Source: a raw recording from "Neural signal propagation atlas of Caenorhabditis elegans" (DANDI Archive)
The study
The authors activate head neurons one at a time with a cell-sized two-photon spot, usually about every 30 s, while imaging calcium across the head, and compare how activity propagates with the anatomical wiring.

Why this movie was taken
It is a 59 s excerpt from one of many recordings collected for the atlas, not chosen for what it shows; it may be uneventful. An immobilized, awake L4 larva (worm 73, AML462, wild-type background) expresses nuclear GCaMP6s (brighter with more calcium) and the light-activated actuator GUR-3/PRDX-2 throughout its neurons. Left: fluorescence; small spots are neuronal nuclei, much larger blobs probably not neurons. Right: dF/F against the first 7 s, orange up, blue down, saturating at ±76%, each frame averaged with the previous one. Two volumes/s; each frame is a maximum projection of about 25 planes, so depth is lost. No motion or bleaching correction; movement gives paired orange and blue edges. Scale not recorded; view may be rotated or mirrored. Pulses: AIML, 7.4–7.9 s (34% from left, 45% from top of each panel); ASIR, 44.2–44.7 s (63%, 62%). A ring marks the aim from 3 s before each pulse, red during it. A flash only during a pulse can be artefact.

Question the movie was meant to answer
Does calcium change in the targeted neuron or in other neurons around each stimulation, and if so where, when and in which direction?

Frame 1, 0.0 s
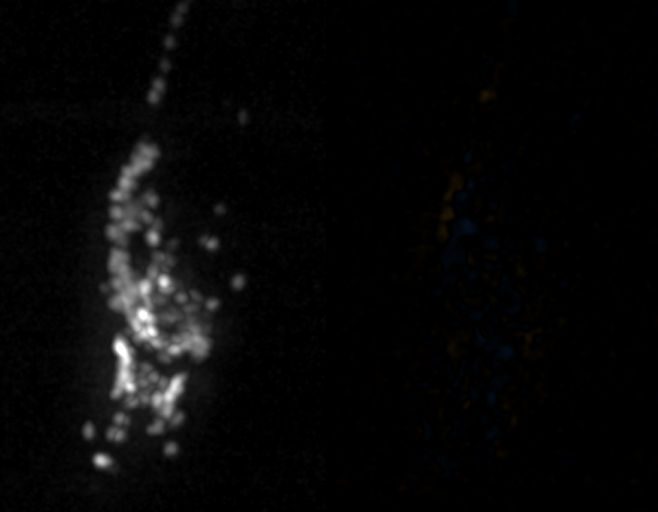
The head nervous system of this L4 worm is at rest before stimulation, its neurons seen as GCaMP6s-filled nuclei. The string of spaced nuclei is probably the anterior ventral cord, leading into the crowded retrovesicular and ventral ganglia along one side. The nose would then lie at the opposite end, and the gap between the two dense nuclear groups probably holds the nerve ring, the neuropil where most head neurons connect.

These neurons signal mainly through graded potentials and calcium entry, using chemical synapses, gap junctions and neuropeptides, all available in this wild-type background. Nuclear calcium follows cytoplasmic calcium with some delay, and GCaMP6s decays slowly, so responses should outlast each pulse. GUR-3/PRDX-2 lets light depolarize a chosen cell: first AIML, a ventral-ganglion interneuron, then ASIR, an amphid chemosensory neuron. The test is whether either cell responds and whether its partners are excited or inhibited.

Static nuclear brightness mostly reflects expression and overlap in depth, so the brightest nuclei are not necessarily the most active. No neuron stands out in dF/F. The ventral ganglion rises faintly along its outer edge and falls along its inner edge, which fits a slight tissue shift better than calcium; this frame also belongs to the baseline.

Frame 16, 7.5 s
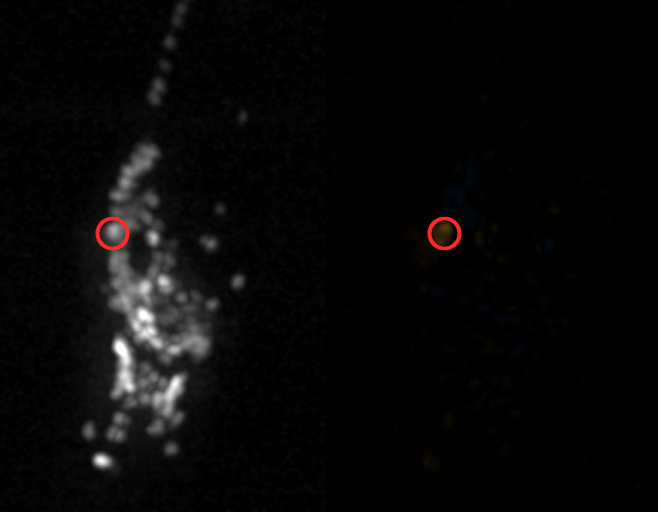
AIML is now receiving its light pulse. Its nucleus brightens within the aim while the rest of the head stays near baseline, but this is not yet evidence of a calcium response. GUR-3 is a gustatory-receptor relative that works with the peroxiredoxin PRDX-2; in other *C. elegans* neurons the pair senses light and hydrogen peroxide. Here it should depolarize AIML and let calcium enter, but that calcium must still build up and reach the nucleus. The brightening appears as the pulse begins, and a faint haze spreads past the ganglion's outer edge where no nuclei lie. Both fit fluorescence excited directly by the spot, perhaps with the first calcium mixed in. A real response should outlast the pulse.

Before the pulse, the neurons showed only weak, scattered flicker that reversed between frames, so the network was quiet. No partner of AIML has clearly changed. The faint dimming along the retrovesicular side is no stronger than that flicker, so it does not indicate inhibition.

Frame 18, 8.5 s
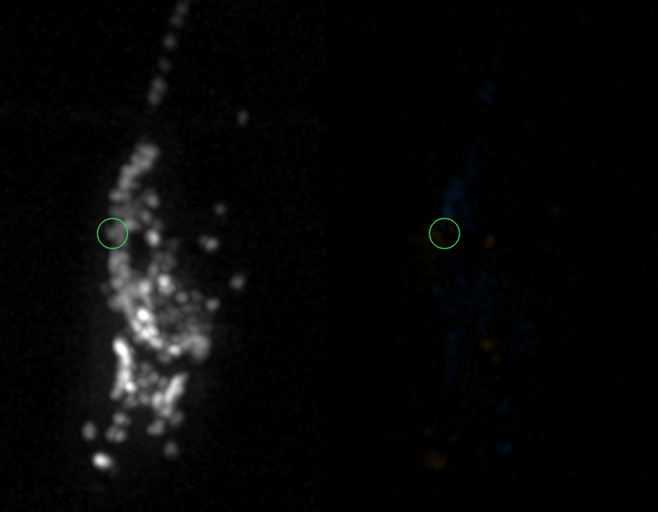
AIML shows no calcium rise outlasting its light pulse so far. Its nucleus was brightest at 7.5 s, already dimmer at 8.0 s, and is back near baseline now. The haze beyond the ganglion's edge faded along with it. GCaMP6s usually takes a second or more to release calcium and dim, so a collapse within about half a second points to fluorescence excited directly by the spot. The faint remnant at the aim is probably carried over by frame averaging. AIML may still have depolarized too weakly to register, or its nuclear calcium may rise later.

No partner has clearly responded. A nucleus across from AIML and a small group beside the nerve-ring gap are slightly brighter over the last two volumes, too weak to call excitation. The retrovesicular dimming, which I had dismissed as flicker, has persisted. It could be a real calcium fall, but some of these nuclei were already losing about 2-3% of their signal per second before the pulse, so AIML cannot have started it, and nothing here shows inhibition by AIML.

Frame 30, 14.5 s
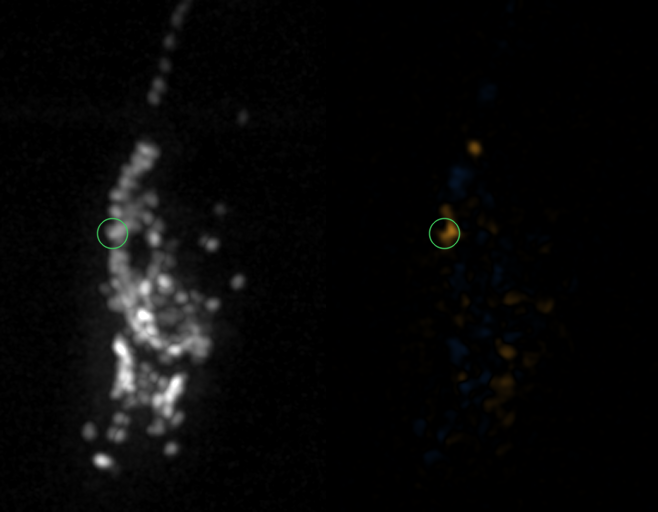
Calcium is now rising in the ventral ganglion at AIML's position, but late. The aimed area fell back after the flash, brightened faintly from about 11.5 s, then climbed between 13.5 and 14.5 s, too late for direct excitation by the spot. The rise includes the nucleus the spot had lit, though it is stronger on the aim's inner side. AIML may have depolarized slowly through GUR-3/PRDX-2 or through feedback from its partners: three of four aimed sites in two other worms of this dataset also flashed for one volume and rose only about 2-9 s later. Equally, a neighbour may be spontaneously active, since an adjacent nucleus outside the aim rises as well.

A neuron at the cord end of the retrovesicular ganglion stepped up at 11 s and is now about 50% above baseline, a sustained change in one nucleus. It could be a downstream partner or share an input with AIML, since it began before the main climb at the aim.

Several nuclei near the nerve ring have begun to brighten together since about 14 s, by roughly 15-25%. The head has not shifted sideways, so these are probably early calcium rises, although flicker between volumes blurs each value. The retrovesicular dimming wavers but persists; having begun before the pulse, it does not establish inhibition.

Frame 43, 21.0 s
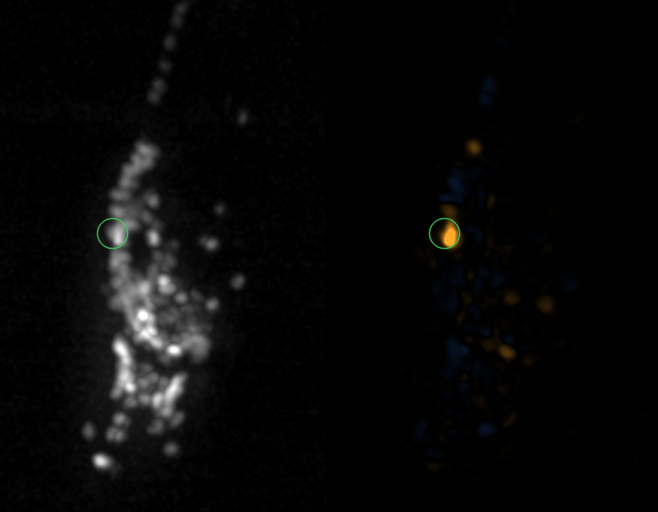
Calcium has built up strongly in one ventral-ganglion neuron at the inner edge of AIML's aim, and this neuron now dominates the head's activity. Its nucleus climbed steeply through 16.5 s, reached the display limit by about 18 s, and has kept brightening in raw fluorescence to nearly three times its baseline. Its neighbours behave differently: the outer part of the aim, which the spot had lit, levelled off at about +50% from 17.5 s, and the adjacent nucleus outside the aim peaked near 17.5 s and is already falling. At least two neurons therefore overlap here. The sustained rise suggests prolonged calcium entry, perhaps through voltage-gated channels held open by lasting depolarization. The dominant cell could be AIML responding late, or a neighbour joining a smaller, earlier AIML response.

The cord-end retrovesicular neuron peaked at about +60% around 16-18 s and stays moderately elevated without following this climb.

Five nuclei around and beside the nerve ring also rose together from about 14 s, reached some 30-50% above baseline near 16.5 s, and have partly faded. Sideways movement is negligible and the rises fill whole nuclei, so movement is an unlikely cause. They may be recruited through the ring, or share a spontaneous drive with the ventral-ganglion neuron. The patchy dimming elsewhere still does not establish inhibition.

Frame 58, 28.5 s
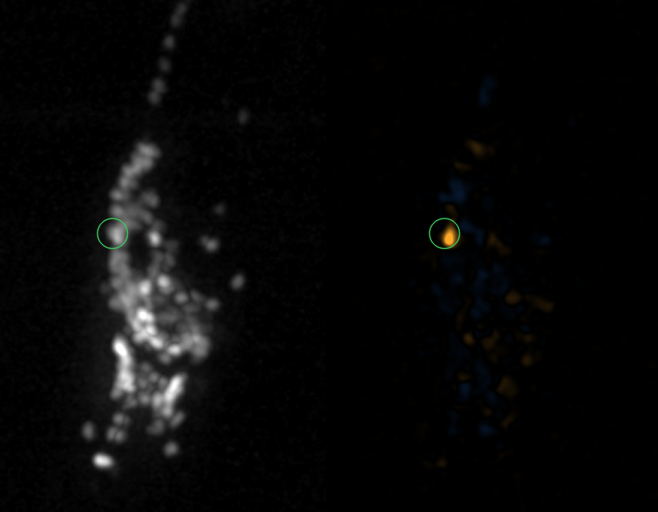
The active ventral-ganglion neuron has passed its peak and is starting to recover. Its calcium signal was highest from about 22 to 27 s, near three times baseline, and has dropped to roughly two and a half times by 28.5 s. The display limit hid this: the nucleus looked level from 18 to 27 s while its raw fluorescence was first still rising. GCaMP6s decay alone is unlikely to sustain so long a signal, so calcium probably kept entering through lasting depolarization. The decline may mean those channels are closing while pumps clear calcium. The head has not shifted sideways, although brightness still flickers from volume to volume.

The adjacent nucleus peaked near 17.5 s and fell most of the way back while the active neuron was still climbing, so it is probably a separate neuron with a shorter response, not spillover. The cord-end retrovesicular neuron stayed moderately raised through 27 s; its smeared signal now is within its usual flicker. Of the nerve-ring nuclei that rose together near 16.5 s, most have faded and one or two remain about 25% above baseline. Propagation from AIML remains unproven, and the active cell's identity remains open.

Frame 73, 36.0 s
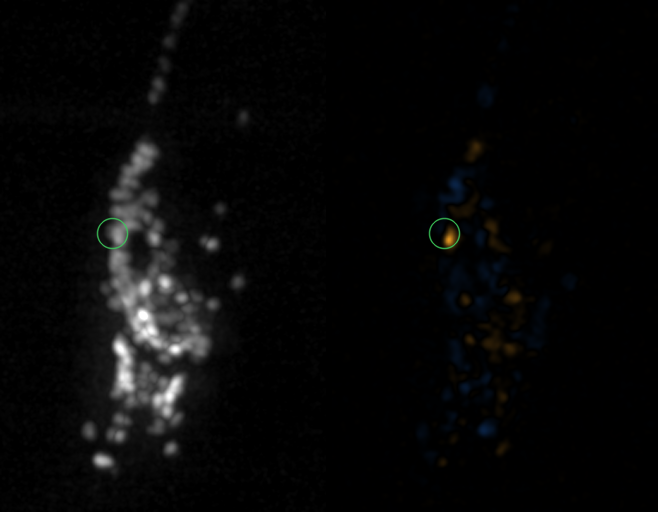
The active ventral-ganglion neuron is recovering, but slowly and in stages. After its drop near 28 s, its signal held at roughly 130-140% above baseline until about 33.5 s, then eased to about 110% by 35-36 s. This is slower than GCaMP6s alone would usually impose, so calcium entry is probably tapering while pumps and exchangers clear what remains. It fits a long, graded active state. The outer part of AIML's aim, which the spot had lit, has meanwhile returned to about baseline, so the lasting signal comes from the inner cell. That does not tell us whether the inner cell is AIML or a neighbour.

The cord-end retrovesicular neuron is again a compact raised spot, so its smear at 28.5 s was mainly flicker. It too has eased, from about 55% above baseline at 22-27 s to about 35%. Its slow decline runs broadly parallel to the ventral-ganglion neuron's, so the two could share a drive, though slow parallel trends cannot show coupling.

Two nuclei near the nerve ring are weakly raised in most volumes. A broader brightening at 33.5 s had largely faded by 35 s, so it is not evidence of propagation. ASIR has not yet been stimulated.

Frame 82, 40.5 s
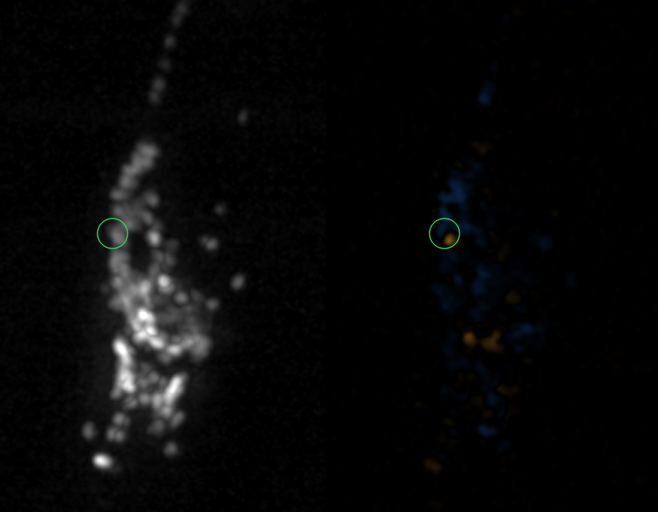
The active ventral-ganglion neuron is still returning toward rest, more than thirty seconds after AIML's pulse. Its nucleus stayed clearly raised through 40 s, then shrank to a dimmer spot by 40.5 s, about 50% above baseline. Calcium entry is probably winding down while pumps and exchangers clear what remains. Brightness jumps from volume to volume in many nuclei at once, without sideways movement, so the size of this last step is uncertain.

The cord-end retrovesicular neuron, which averaged 35-40% above baseline through 39.5 s, is only faint at 40-40.5 s. Its calcium may be falling alongside the ventral-ganglion neuron's, but two low volumes do not prove it.

Signals beside the nerve ring strengthened at 39 s, weakened at 40 s and returned at 40.5 s beside a dimmed region. Such alternation is too quick for GCaMP6s and fits uneven sampling in depth better than recruitment. Bleaching does not explain the dimming in the retrovesicular and ventral ganglia: the typical nucleus has lost only about 2%, while several there are down 20-35%. Calcium may really be lower in those neurons, or they may have drifted slightly in depth. ASIR will be tested against an unsettled baseline.

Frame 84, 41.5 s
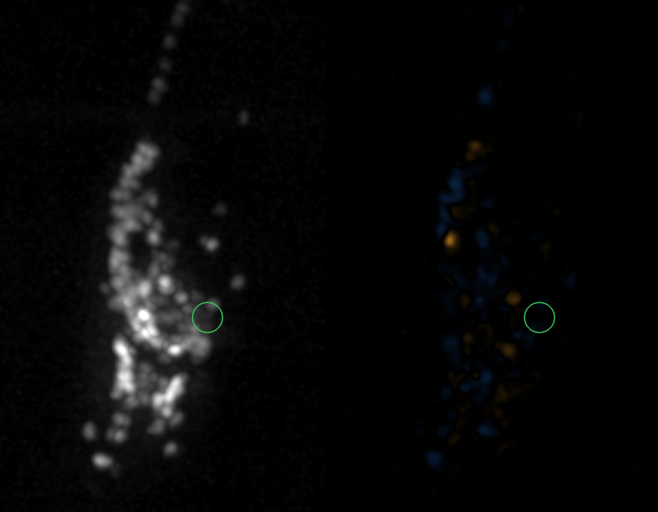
The head network is still unsettled as the aim moves to ASIR, and no new activation is evident before its pulse. At ASIR's position, calcium reads close to baseline. The aim covers a dim stretch with a nucleus at its edge, so a response could be hard to assign to one cell. That edge nucleus had risen by nearly half around 16.5 s, without any pulse to ASIR, and is now back at baseline.

The active ventral-ganglion neuron has not finished recovering: it is again 75-85% above baseline at 41.0-41.5 s. The cord-end retrovesicular neuron also regained a compact raised spot. Nearby nuclei look sharper at the same moment and the head has not moved sideways, so the volumes probably sample slightly different depths. Calcium in both neurons has therefore probably stayed raised, though a small fresh rise is possible.

The paired signals beside the nerve-ring gap faded while a nearby spot strengthened, and the bright nucleus near the nose dimmed. These quick, opposite changes fit uneven depth sampling better than propagation, and ASIR has not yet been stimulated.

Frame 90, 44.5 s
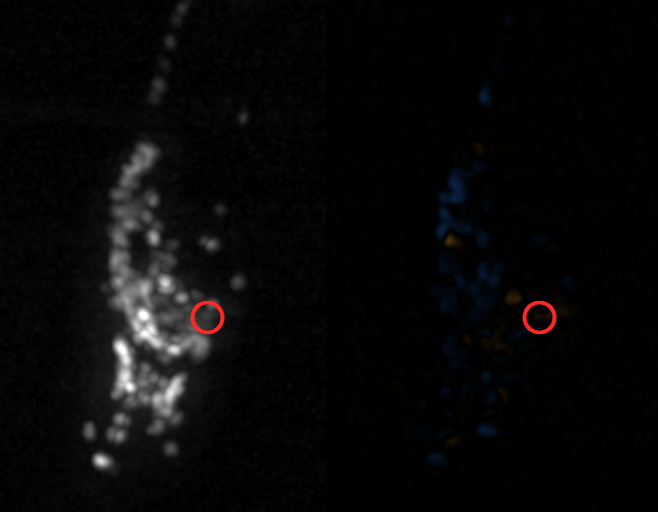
ASIR is now receiving its light pulse, but no clear calcium response has appeared. The dim nucleus inside the aim is about 75% brighter in this one volume, and a faint glow extends past its outer edge, away from the dense ganglion. In absolute terms this is weaker than AIML's flash, but relative to its dim resting signal it is of similar size, and it again coincides with the light, so direct excitation is the simplest reading. Any calcium entering through GUR-3/PRDX-2 has had little time to reach the nucleus. The nearby raised nucleus is not a convincing partner response, since it has averaged 20-30% above baseline since well before this pulse.

The active ventral-ganglion neuron continues its uneven return toward rest: after 41.5 s its signal shrank, arguing against a lasting fresh rise. The cord-end retrovesicular neuron also fell to a faint trace, so its elevation is probably ending too. Nuclei beside the nerve-ring gap brightened at 42-43 s and largely faded by 44 s, before stimulation, so ASIR cannot have caused this. The bright nucleus near the nose rose and fell again, within its usual flicker. The broad retrovesicular dimming predates the pulse.

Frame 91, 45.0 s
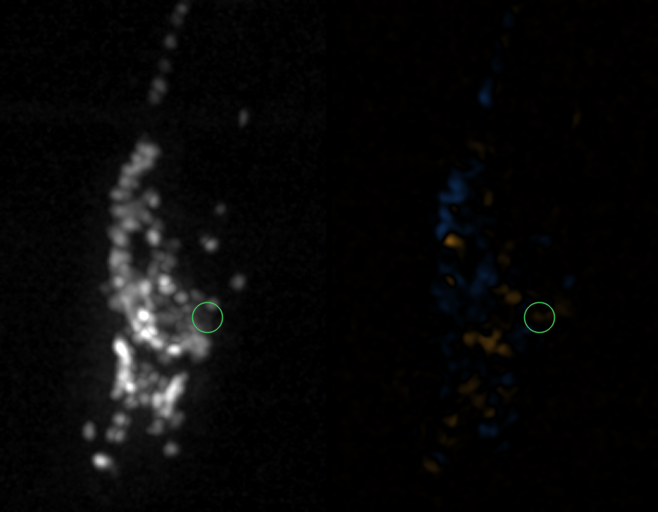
ASIR shows no calcium response just after its pulse. The aimed nucleus is back at its resting level in this volume's own fluorescence; the faint brightening still seen at the aim in dF/F is the flash carried over by frame averaging. A signal that vanishes within half a second is too fast for GCaMP6s, so it was almost certainly direct excitation. Slow calcium entry through GUR-3/PRDX-2 may not have reached the nucleus yet, so the next few seconds matter more.

Several nuclei beside the nerve-ring gap, and others scattered toward the nose, became brighter together. ASIR could in principle recruit neurons through synapses in the ring, but a similar ring-side rise came and went at 42-43 s, before the pulse. The bright nucleus near the nose also flipped in this half second, and the head has not moved sideways, so uneven depth sampling is the likelier cause unless the rise persists.

The active ventral-ganglion neuron is slightly brighter too, within its recent fluctuations, so its recovery remains uneven. The retrovesicular dimming is essentially unchanged, giving no sign of inhibition by ASIR.

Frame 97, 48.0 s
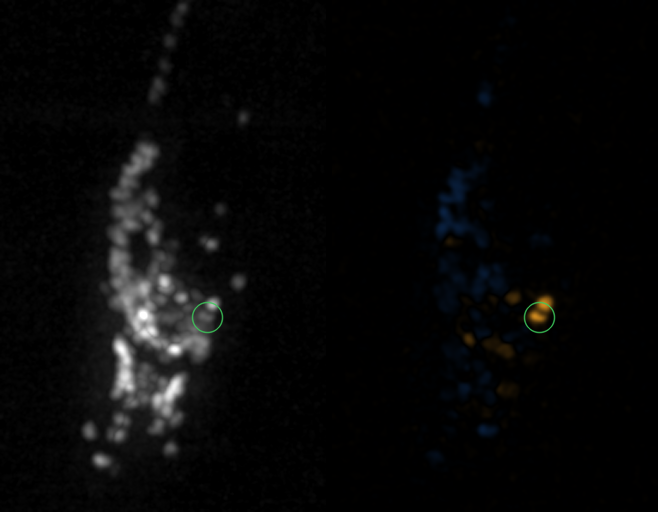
Calcium is now rising at ASIR's aim, in two touching nuclei: one inside the aim and one at its outer edge. The site was back at baseline by 45.0 s, so the brightening during the pulse was direct excitation. Both nuclei began rising at 46.5 s, by about 30% inside and 50% at the edge, and by 48.0 s the inner one is about three times its baseline and the edge one about twice. Both also brighten in raw fluorescence with no matching dark edge, so tissue shift is unlikely to be the main cause.

A lag of about two seconds fits slow GUR-3/PRDX-2 depolarization, followed by calcium entering the nucleus. The inner nucleus is the better candidate for ASIR: it took the flash more strongly and has not risen before. The edge nucleus also rose near 16.5 s, with no pulse here, so it may be coupled to ASIR, share an input, have caught stray light, or be active on its own. Coincident spontaneous activity remains possible.

The broad ring-side rise at 45.0 s faded by 46.0 s, as flicker would. A few of these nuclei brightened again from 47.0 s, too weakly to establish recruitment. The earlier active ventral-ganglion neuron flickered but is now near rest, and the retrovesicular dimming is unchanged.

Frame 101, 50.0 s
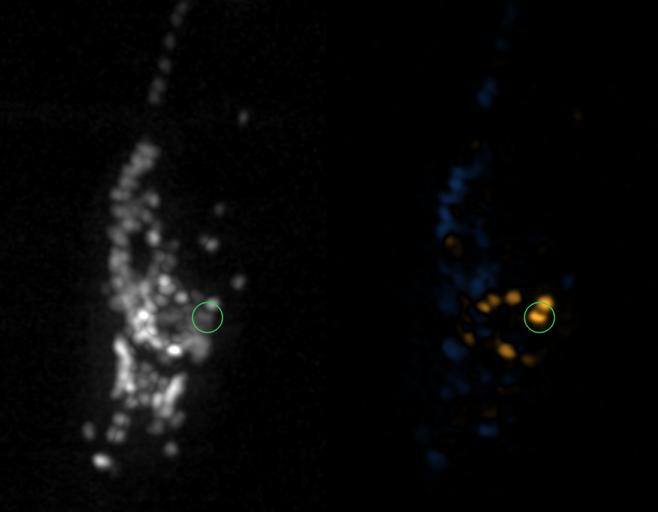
Calcium stays high in the two nuclei at ASIR's aim. Their climb was essentially over by 48-49 s, and they have since held at about three and two times baseline. Lasting more than five seconds past the pulse, this is a real calcium signal, probably including ASIR, with the inner nucleus the likelier candidate.

Other neurons are now joining. A nucleus between the aim and the ventral ganglion, and another at the edge of the nerve-ring gap, brighten steadily and become compact; two more beside the first strengthen mainly by 50.0 s. Unlike the brief ring-side rises at 42-43 and 45 s, these persist, strengthening the case for recruitment that I found weak at 48.0 s. Synapses, gap junctions or peptides could carry it. A shared spontaneous drive could too: some rises began with ASIR's, the first nucleus was already somewhat raised before the pulse, and three of these four also rose with the edge nucleus near 16.5 s.

A few nuclei beside the recruited ones have begun to dim, which could be reduced calcium or a slight change in depth. The earlier active ventral-ganglion neuron remains only weakly raised.

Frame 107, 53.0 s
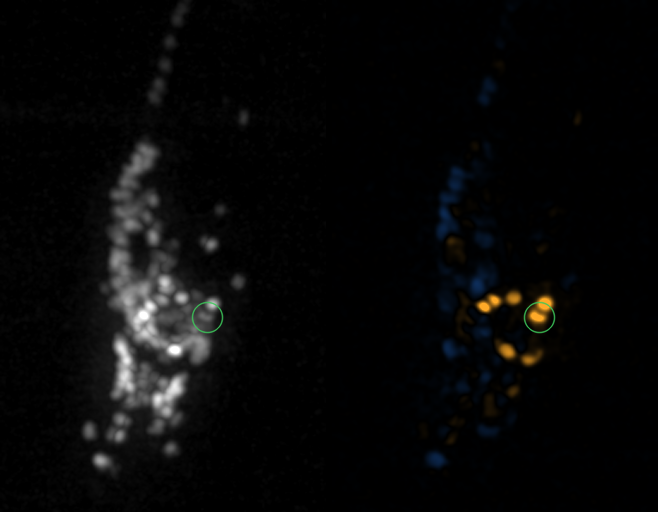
Recruitment around ASIR is strengthening and is unlikely to be only movement. The two nuclei at the aim stay at or near the display limit more than eight seconds after the pulse, which suggests prolonged calcium entry beyond the light's direct action. Of the three nuclei between them and the ventral ganglion, the one closest to the aim largely holds, while the two further in climb, the innermost most steeply after 52 s, to more than double baseline. Along the edge of the nerve-ring gap, one nucleus stays raised and its outer neighbour grows from faint to strong.

Staggered rises over seconds fit slow graded synaptic drive or neuropeptides; the ASI pair expresses more than 20 neuropeptide genes [PMC5933757]. Still, shared spontaneous drive, or background light acting on their own GUR-3, could also produce this pattern.

Some neurons now go the other way. Two bright nuclei flanking the innermost recruited one, near their pre-pulse level until about 46 s, have dimmed gradually and are about a third below the starting level. This could be reduced calcium, even inhibition, but a slow change in depth is not excluded and one trial cannot tie it to ASIR. The earlier active ventral-ganglion neuron only flickers.

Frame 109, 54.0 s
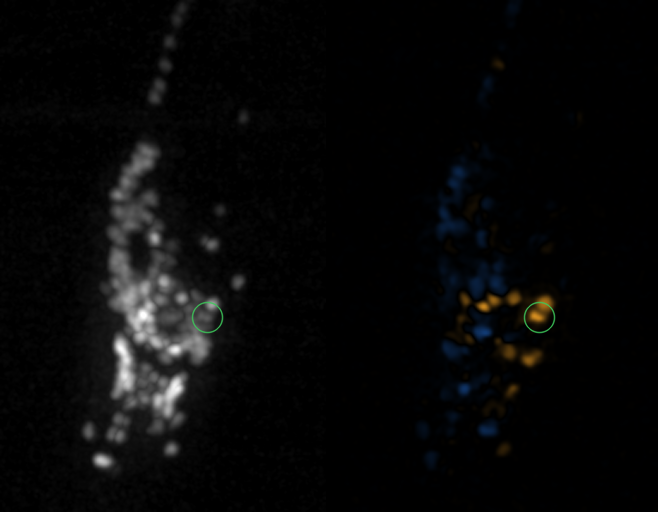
Calcium at ASIR's aim has probably not begun a true fall. Both nuclei there dimmed abruptly at 53.5 s and have partly recovered by 54.0 s, still about twice to nearly three times baseline. GCaMP6s would not dim and recover so fast, and many other nuclei dipped in the same volumes without any sideways movement, so uneven sampling in depth is the likelier cause. Whether calcium entry is easing roughly nine seconds after the pulse must be judged from later volumes.

Most of the recruited neurons weaken at the same time: the three nuclei toward the ventral ganglion and the nearer one at the edge of the nerve-ring gap. Its outer neighbour largely holds. Near-simultaneous falls could mean a shared drive is ending, but nuclei in the ganglia and near the nose also change brightness or shape in raw fluorescence, which again points to sampling.

For the same reason, the new raised spot beside the innermost nucleus does not establish further recruitment. The dim patch by the gap is different: it continues a decline that began several seconds earlier, so it may be a real drop in calcium or slow depth drift, but it does not establish inhibition.

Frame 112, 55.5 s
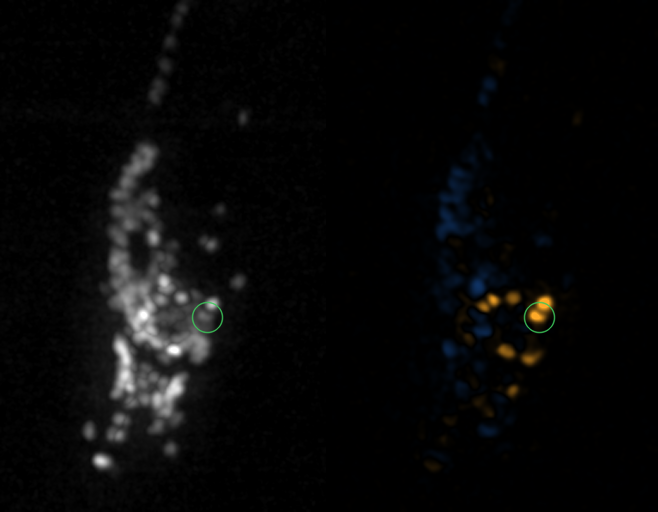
Calcium remains high in both nuclei at ASIR's aim, more than ten seconds after the pulse. They brightened again from 54.5 s and were back near the display limit by 55.0-55.5 s, so the dip at 53.5-54.0 s was not a lasting fall. Calcium entry is therefore probably still balancing removal by pumps and exchangers, through lasting depolarization or feedback from partners.

The recruited neurons also stay active. At the edge of the nerve-ring gap, the nearer nucleus becomes compact and brighter while its outer neighbour holds at about twice baseline. Toward the ventral ganglion, the middle nucleus is still about twice baseline and the one closest to the aim stays moderate, but the innermost, which had climbed fastest, has lost about half of its rise since 53 s. It may be recovering first, though flicker in these volumes leaves that uncertain.

The raised spot beside the innermost nucleus vanished, so it was not recruitment. The two dim nuclei flanking the innermost one remain about a third below their starting brightness, so their decline was not momentary, although its cause is still open. Persistent co-activity cannot separate signalling from ASIR from a shared drive.

